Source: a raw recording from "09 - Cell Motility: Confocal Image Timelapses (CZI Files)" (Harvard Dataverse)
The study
Live cells in hydrogels (3D culture inferred) were imaged hourly in four sessions under three conditions, Control, Stiff and CondMed (inferred: untreated, gel stiffening, conditioned medium), with three gels per condition and three fields per gel. Species, cell type and gel composition are not stated.

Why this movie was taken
It is one raw recording from the motility set: Control, gel 1, field 2, last session. Left (grey): constitutive red fluorescent reporter used for cell tracking, maximum projection of 27 confocal planes (nominal step 5.67 µm). Right: the same signal in red over brightfield (middle plane only), which the authors used to track gel drift. Both panels show one 639 µm field (10x/0.30; 1.07 µm per pixel). Ten frames, 1 h apart, labelled 65-74 h (file clocks suggest up to 1 h earlier); what hour 0 marks is unknown. Drift in xy and focus is uncorrected, so motion shared by the whole field is gel or stage drift. Cells can brighten or fade by entering or leaving the imaged depth; brightfield also shows objects outside it. Contrast is fixed within the movie; the brightest parts saturate. Large round outlines are unidentified.

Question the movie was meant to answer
Do reporter-carrying cells in an untreated gel move or change shape over 9 h, beyond any drift of the gel?

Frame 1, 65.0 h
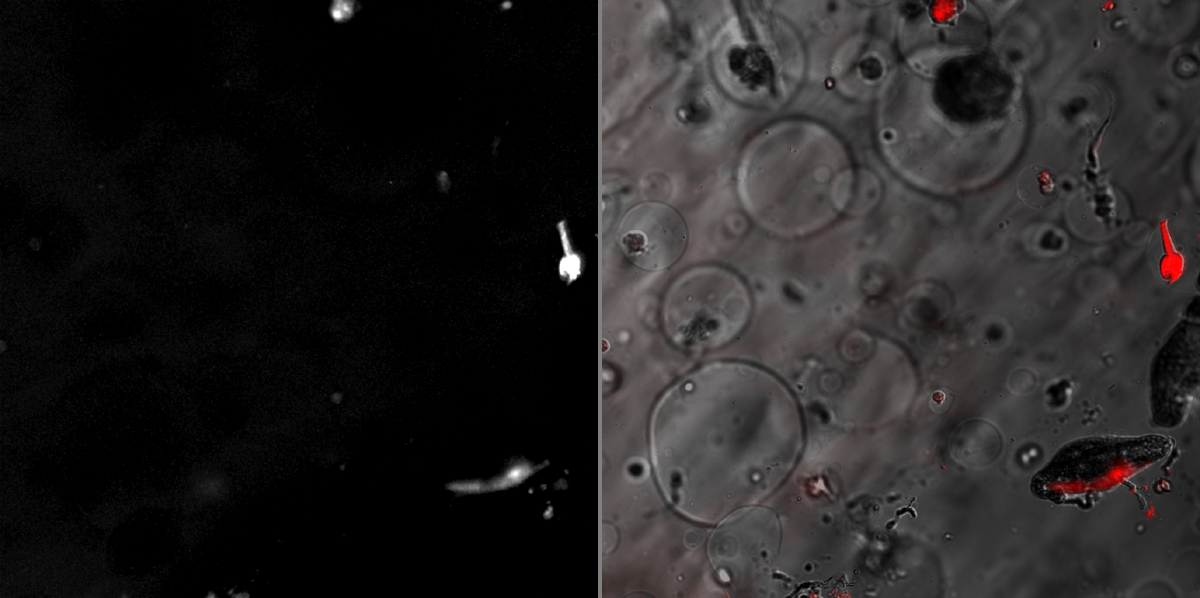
The system is a sparse population of living cells held in an untreated hydrogel, probably in 3D. In other 3D matrices, a cell moves by pushing out an actin-driven protrusion, gripping the matrix and contracting to pull its body forward. Where the mesh is tighter than the cell, it must also degrade or deform the gel, or follow existing gaps. The constitutive red reporter shows cell position and outline, not a signalling state. The hourly series tests whether these cells move or reshape independently of gel drift.

At 65 h the labelled cells already differ in shape. One bright cell near the right edge has a compact body with a single thick process, about 65 µm long overall, so it is polarised, although one frame cannot show whether the process is extending or retracting. Another is stretched over roughly 110 µm along a dark, lens-shaped body, perhaps spreading on its surface or inside a cavity; small reporter-positive pieces nearby could be process tips or cell debris. The cell at the top edge is compact, and a few others are small and dim, either dying, weakly expressing or partly outside the imaged depth. Many dark granular clumps, some within the round outlines, carry little or no reporter and may be dead or unlabelled cells.

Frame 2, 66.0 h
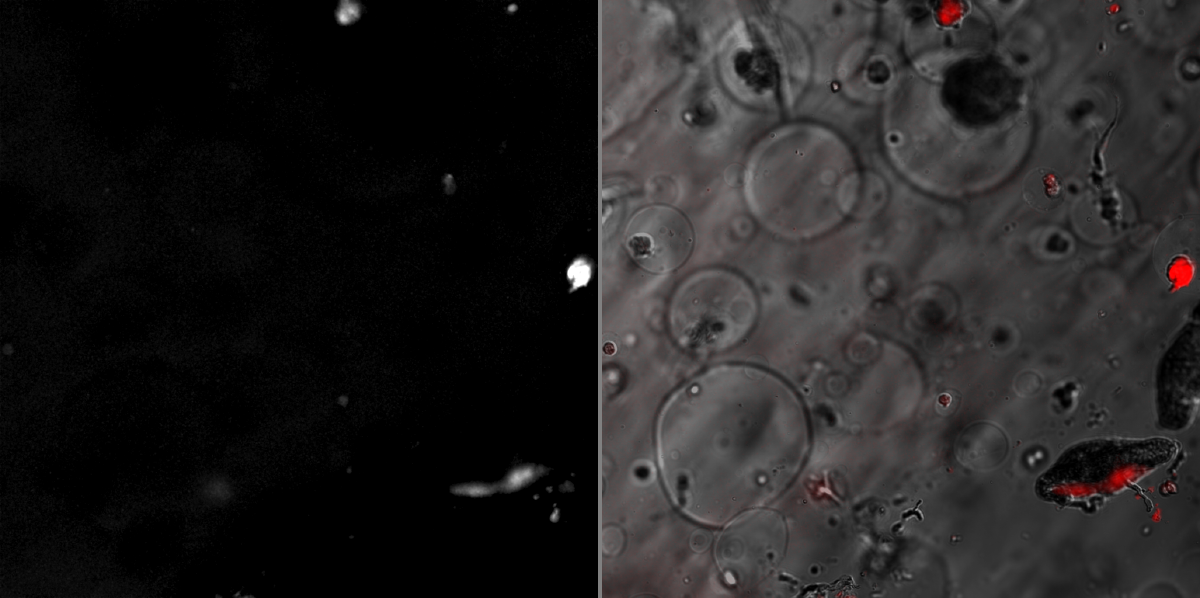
The polarised cell near the right edge has withdrawn its long process within the hour, so a protrusion is not fixed in place here even when it is longer than the cell body. The roughly 35 µm process is gone and the cell is now a compact body about 30 µm across, keeping only a short point at the opposite end. Because the body stays bright and the projection spans many planes, retraction explains this better than the process leaving focus. Probably the process tip lost its grip on the gel and actomyosin contraction pulled it in; rounding before division or early death remain possible.

The whole field shifted about 7 µm, which is drift. Beyond that, this cell's body moved only some 5 µm, away from the lost process, so this is reshaping more than migration. The elongated cell on the dark body keeps its place but looks softer and has lost its thin tip, perhaps partly through defocus.

Two quieter cells also change. An unlabelled dark process in the upper field lengthens by about 20 µm from a clump that itself stays put, and now touches the rim of a neighbouring round outline. A dim labelled cell below the largest round outline goes from lobed to star-like in brightfield without its reporter moving. A slight focus change could contribute to either. Most dark clumps moved only with the drift.

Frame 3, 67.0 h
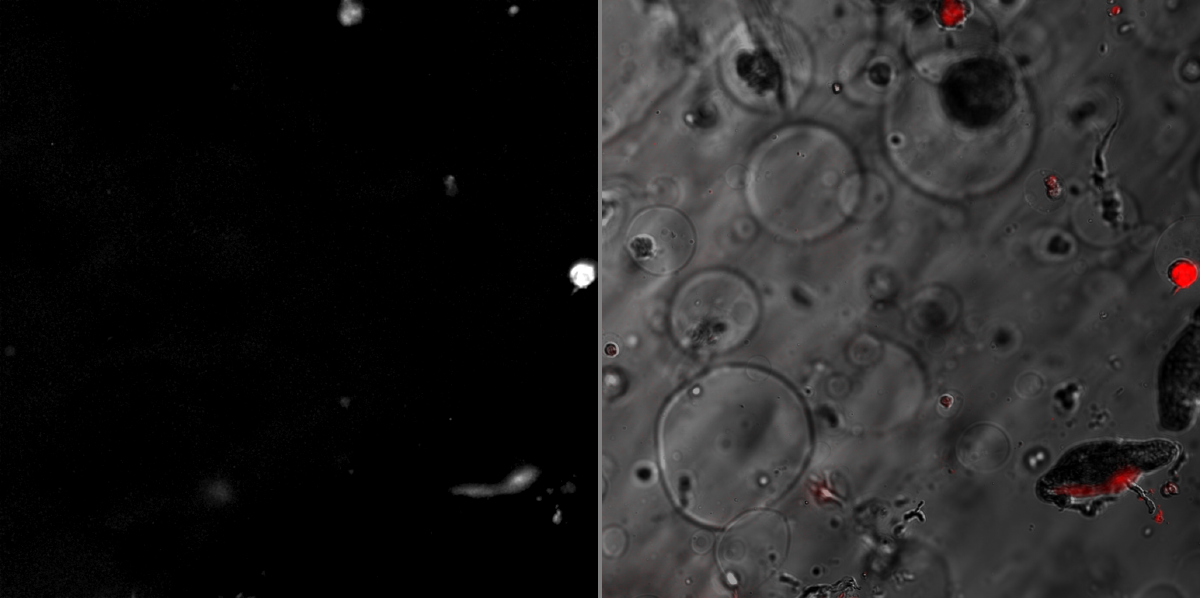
The cell near the right edge keeps rounding up: its body is now an almost smooth sphere about 25 µm across, and the short point on it has narrowed to a thin spike. The spike is probably a retraction fibre still anchored in the gel, since its tip kept its place to within about 1 µm while cortical tension pulled the rest of the cell round. Such fibres form both in mitotic cells and in interphase cells that lose adhesion [PMC10165398], so they do not decide the cause. The body moved only with the 2-3 µm drift of the field, so this cell changed shape without travelling. Its reporter remains bright, which argues against a ruptured membrane, but rounding before division, early death and simple loss of adhesion all remain possible.

The elongated cell is also reshaping. One tip has drawn in by about 10 µm, leaving a compact bright body at that end, while the opposite arm is thinner and more even and its far end has barely moved. This probably reflects one-sided retraction and redistribution of cytoplasm; a small change of depth could contribute.

The large dense clump beneath the top cell, roughly 85 µm across, shifts about 4 µm inside its round outline, and one margin draws in by about 10 µm. Other clumps hold still, so it is loose or active, perhaps a live unlabelled cluster, though passive settling is possible.

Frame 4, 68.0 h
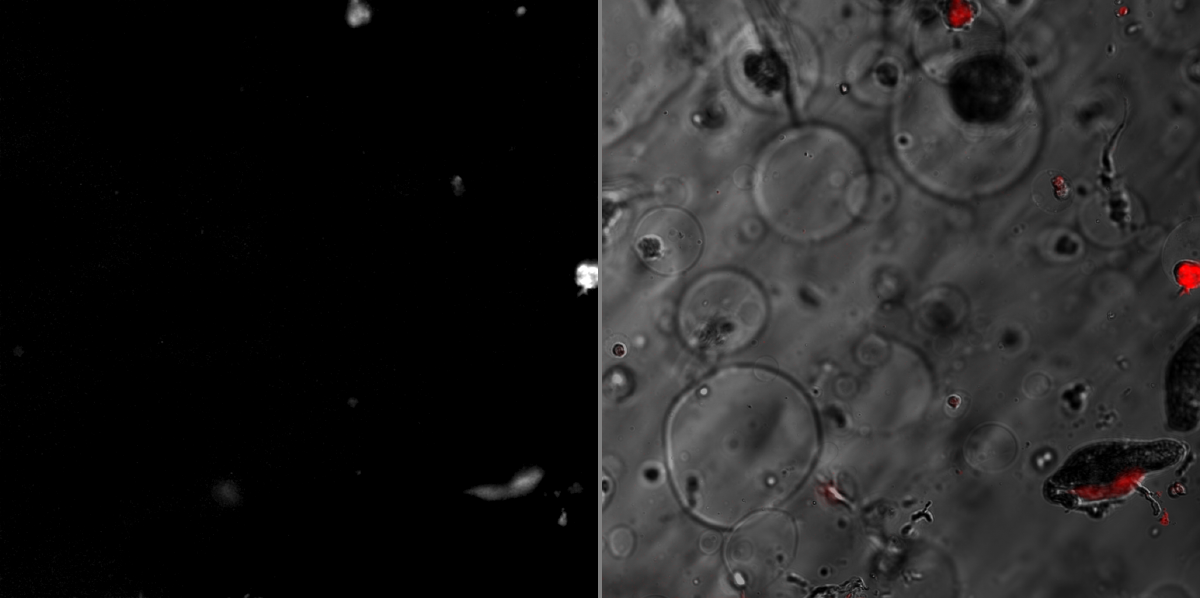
The compact cell at the right edge has lost its smooth outline. Its surface is now lumpy and its interior mottled, as if the cortex were bulging in several places. Dynamic blebs or short new protrusions could produce this, as could early apoptosis. Two daughters cannot be ruled out because drift has carried part of the cell out of view. The still-bright reporter argues against major leakage. Its lower spike now looks forked and moved with the roughly 8 µm field drift, which supports anchorage in the gel.

The elongated cell is now shortening mainly from its other end. The thin arm drew in by 7-9 µm relative to the gel and the middle thickened, while the opposite end moved in by only about 3-5 µm. Probably actomyosin contraction is pulling cytoplasm back into the body, so the cell contracts more than it travels; its general dimming may exaggerate the loss.

The dim labelled cell below the largest round outline is becoming a spindle, with a process pointing toward the neighbouring clump; its reporter stays in place, so it is probably spreading, not travelling.

The unlabelled dark process in the upper field had faded back from the neighbouring round outline and now reaches it again, 15-20 µm longer. The clump it grows from has not moved, so renewed extension is likelier than drift, although a focus shift is possible.

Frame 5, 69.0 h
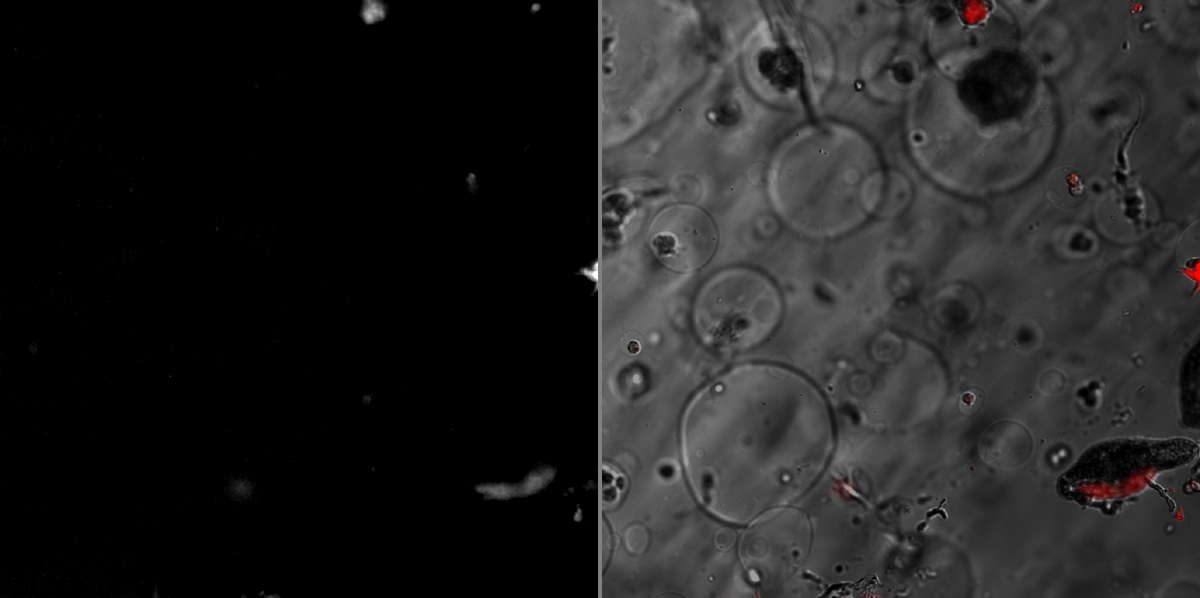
The cell at the right edge is putting out points again. The lumpy surface of 68 h has given way to a star-like outline, and a new tapered process reaches roughly 10 µm farther from the body than the field's drift of about 16 µm accounts for. Probably actin-driven protrusion has resumed as rounding tension eased. This weakens the early-death reading from 68 h, but re-spreading after division stays open because drift has carried most of the cell out of view. Its lower spike again moved with the gel, consistent with anchorage.

The elongated cell has stopped shortening and pushes its tapered end back out by 5-8 µm, while the opposite end draws in by only 2-3 µm. The reporter is now as bright at the tapered end as at the other, as if cytoplasm had flowed toward the extending tip; a tilt in depth could contribute.

The unlabelled dark process in the upper field now crosses the rim of the round outline, perhaps 15–20 µm farther. With neighbouring structures similarly focused, this favours real extension over a focus change. Drift has also brought an unlabelled granular clump with a dark arm into fuller view at the opposite side of the field. Small compact labelled cells only drift.

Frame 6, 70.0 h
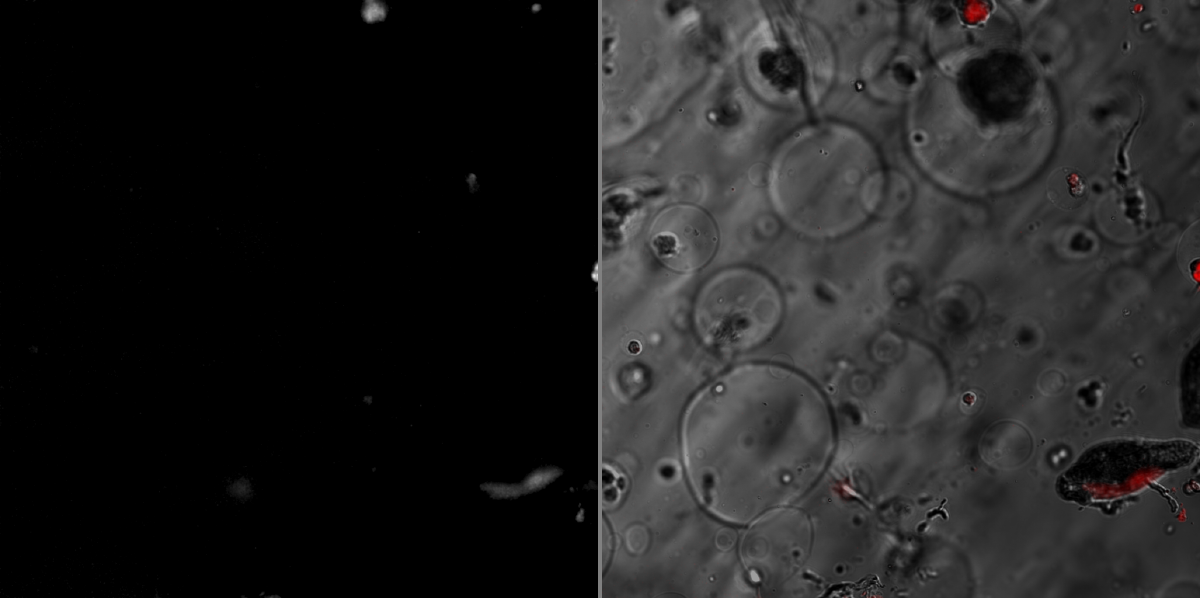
The cell at the right edge has pulled its new points back in, so the protrusions seen at 69 h lasted no more than about an hour or two. The gel barely drifted this time, so the change belongs to the cell: the visible tapered process shortened by roughly 11-15 µm, leaving a blunt, two-lobed edge. The lower spike has shrunk to a faint stub, though some loss may be dimming, since small labelled pieces also dim slightly this hour. Probably the new process did not grip the gel firmly, and cortical contraction drew it back. That fits repeated failed spreading, but blebbing or dying cells can also cycle through shapes, so the 69 h recovery is less secure. Most of the cell lies out of view.

The elongated cell shifted about 4–5 µm along the dark body, both ends in the same direction and with little length change. At the tapered end this undoes the previous hour's extension, and the brightness returns to the opposite end. Reversible reshaping or a change of tilt therefore fits better than the start of a crawl.

The unlabelled dark process in the upper field has stopped extending, and its part inside the round outline is fainter. The compact labelled cells stayed put.

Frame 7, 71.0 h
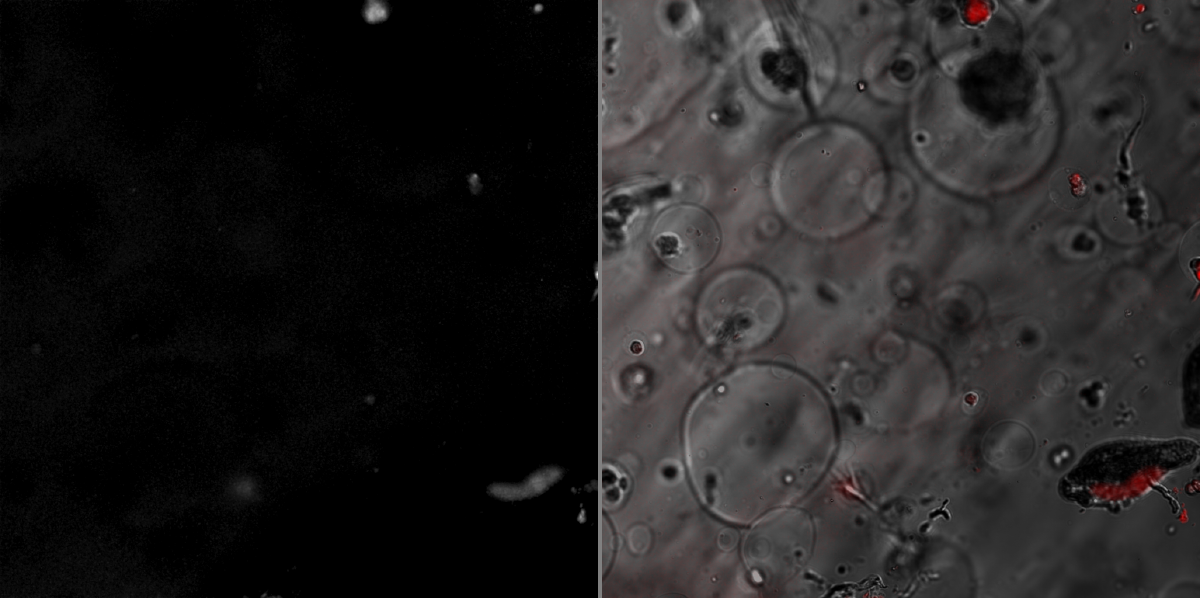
An unlabelled cell or clump at the side of the field opposite the edge cell has thickened its arm within the hour, the largest shape change now in view. The arm's dark area roughly doubles, and its tip advances about 5–8 µm until it abuts a small round outline. The neighbouring outlines stay equally sharp, so this is not a general focus change, though the arm may have swung into the imaged plane as well as grown. Probably cytoplasm is moving into a protrusion that uses this boundary as a foothold. Meanwhile the upper unlabelled process withdraws from inside its round outline, back to the rim.

The elongated cell contracts again. Beyond the field's 2–3 µm drift, its tapered end drew in by about 4-6 µm while the opposite end stayed in place, and the tapered end became blunter. Probably that end lost some grip; a slight depth shift could explain part of it.

The edge cell is mostly out of view, but its lower spike has reappeared, reaching about 5 µm beyond its 69 h tip. This suggests renewed extension, although brighter imaging could help reveal it.

A faint haze returns across the gel and several small labelled objects brighten. Other control gels do the same at this hour, so this is an imaging effect and not higher reporter expression. The top cell and small labelled cells follow the drift.

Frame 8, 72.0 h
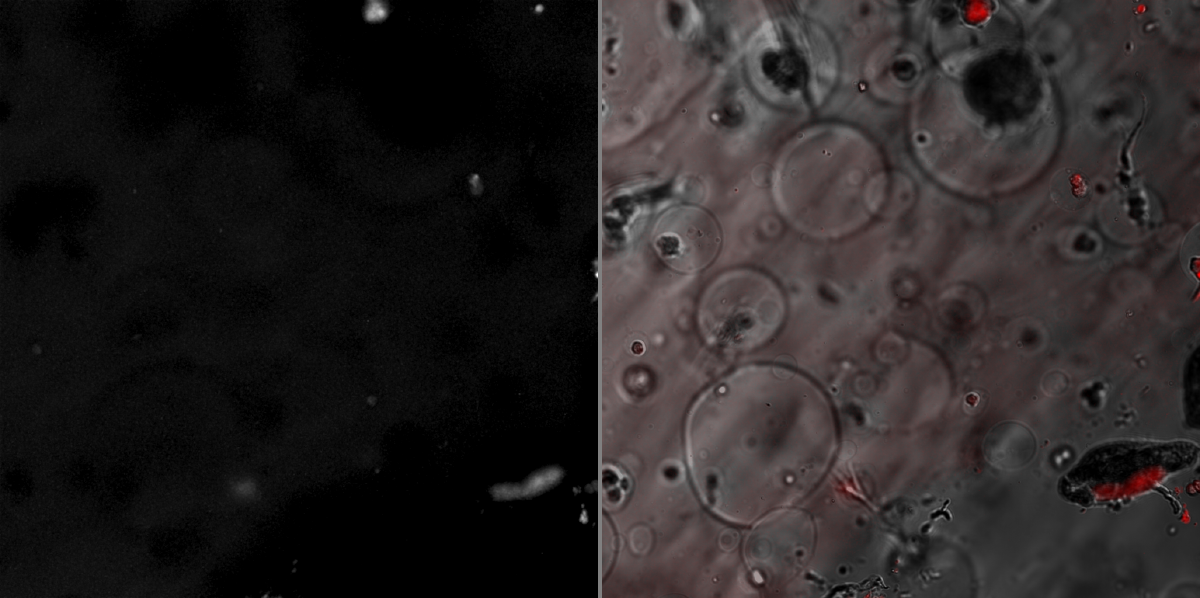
The unlabelled arm that thickened at 71 h is now bending: its tip turns along the small round outline and sends out a fine extension about 10 µm past its former end. The arm itself keeps its width, so the thickening was not a single-hour flicker. Probably the boundary deflects the protrusion and guides it along the rim, though contact in depth cannot be seen.

The elongated cell has stopped shortening and is instead rearranging along its length. Its ends stay within about 2 µm of where the field's roughly 1 µm drift would put them. Even so, the end that held still last hour is now brighter and the bend in the middle is sharper. Probably cortical tension is still pushing cytoplasm toward that end while both tips hold. Part of the brightening is shared with other labelled objects, so it is not all redistribution, and a slight depth change could look similar. Either way, the cell is not travelling.

The haze has strengthened, as it does in other control gels, and does not report reporter expression in cells. Dark patches in it match some of the dense clumps, as if they block or exclude the light.

The upper unlabelled process is fainter near the rim. Its parent clump and the rim keep nearly the same sharpness, so partial withdrawal is likelier than defocus, without being certain. The top cell and small labelled cells follow the drift.

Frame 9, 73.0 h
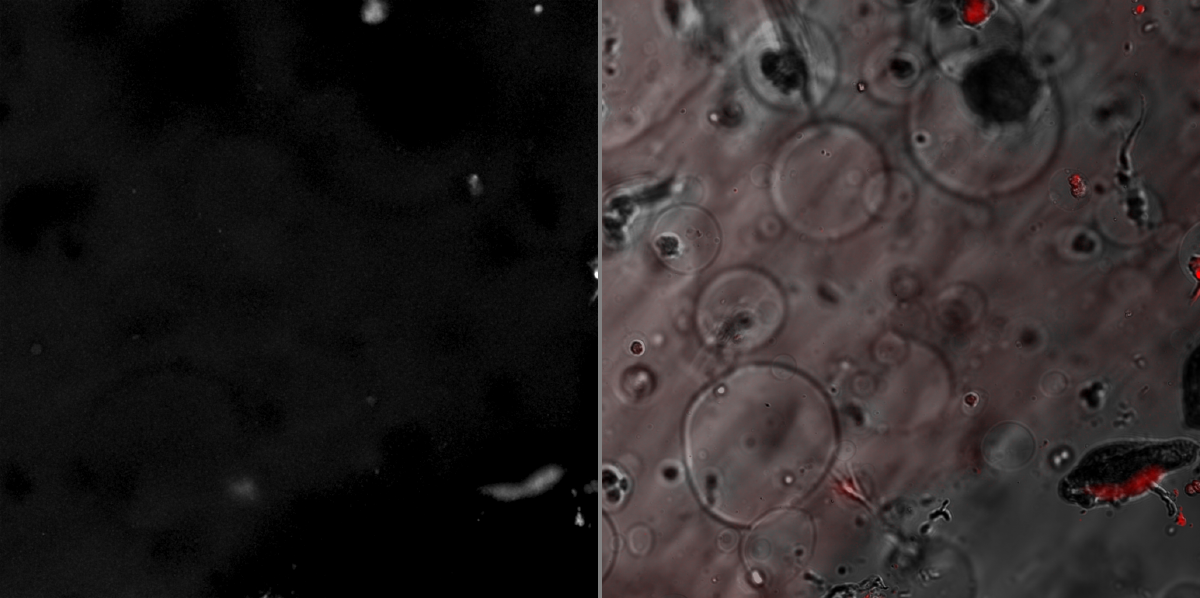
The elongated cell has reversed and is spreading again. Its tapered end, the one that drew in at 71 h, now reaches roughly 8–9 µm farther along the dark body, although the field drifted only about 1 µm. The opposite end has barely moved, and the body is smoother, without the bright end and sharp bend of 72 h. Probably actin-driven extension resumed at the narrow tip as cortical tension eased, letting cytoplasm flow back along the cell. A small tilt or depth change could contribute to the smoother outline. Alternating contraction and extension around a held end moves the cell little, so it is reshaping in place rather than migrating.

The unlabelled arm on the opposite side of the field keeps growing: its fine curved tip reaches another 5-10 µm along the small round outline. The edge cell's visible sliver also puts out a small new point above its persistent lower spike, so it is still changing shape. The upper unlabelled process is a little shorter or fainter again.

Small reporter-positive pieces beside the dark body moved about 2–3 µm beyond drift, so local movement of the support remains possible. The top cell, the small labelled cells and most dense clumps follow the gel, but the large clump below the top cell still shifts slightly inside its outline.

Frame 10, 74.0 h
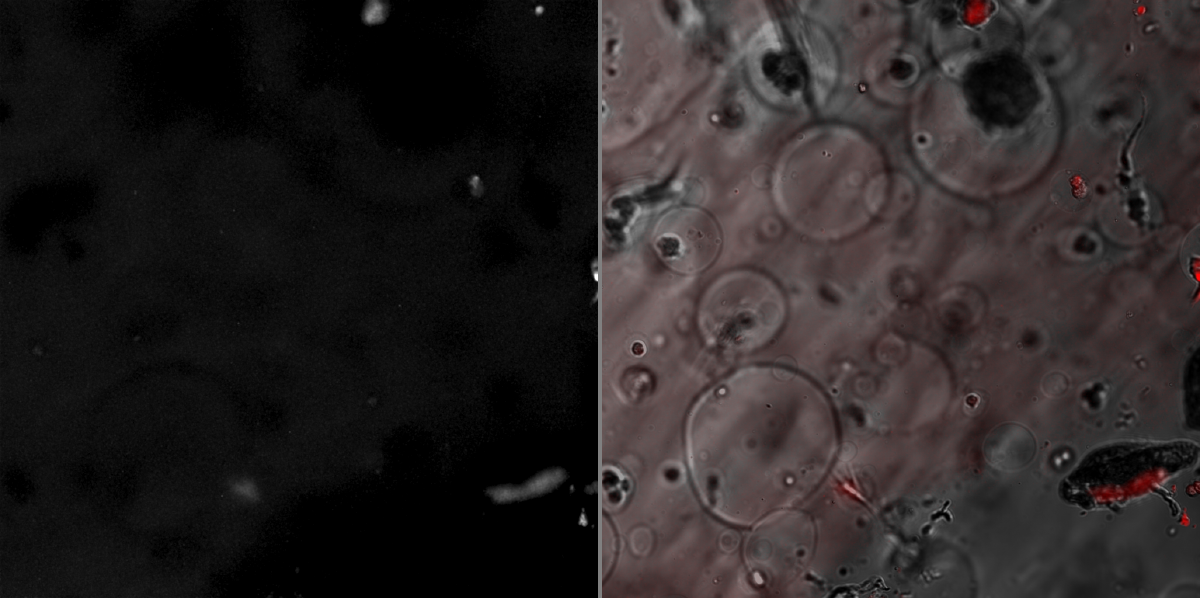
The elongated cell is drawing its tapered end back in, so the spreading seen at 73 h was only partly kept. Beyond a field drift of roughly 1–2 µm, this end retracted about 4-5 µm. The opposite end shifted only 1–2 µm the same way, leaving the cell slightly shorter and its two ends plumper around a narrower middle. Probably the newly extended tip gripped weakly and cortical tension pulled cytoplasm back, though a small tilt could contribute.

The small reporter-positive pieces beside the dark body also moved about 2–3 µm beyond drift, similar to the opposite end. Local movement of the support could therefore explain that end's shift, and crawling need not be invoked.

The unlabelled arm has extended furthest of all: its curved tip is now a continuous dark process, 30–35 µm past where the arm ended at 71 h. Because it grew in the same direction for three hours, this looks like sustained outgrowth, guided by the round outline or steering past it. The upper unlabelled process also lengthens slightly back toward its rim.

The edge cell keeps a bright lobe and its spike, so it has not collapsed. The dim cell below the largest outline remains a spindle with fine lines running from it, its reporter centre unmoved. Over the 9 h, the clearest labelled-cell activity is reversible reshaping, with no sustained migration in cells that stayed in view.

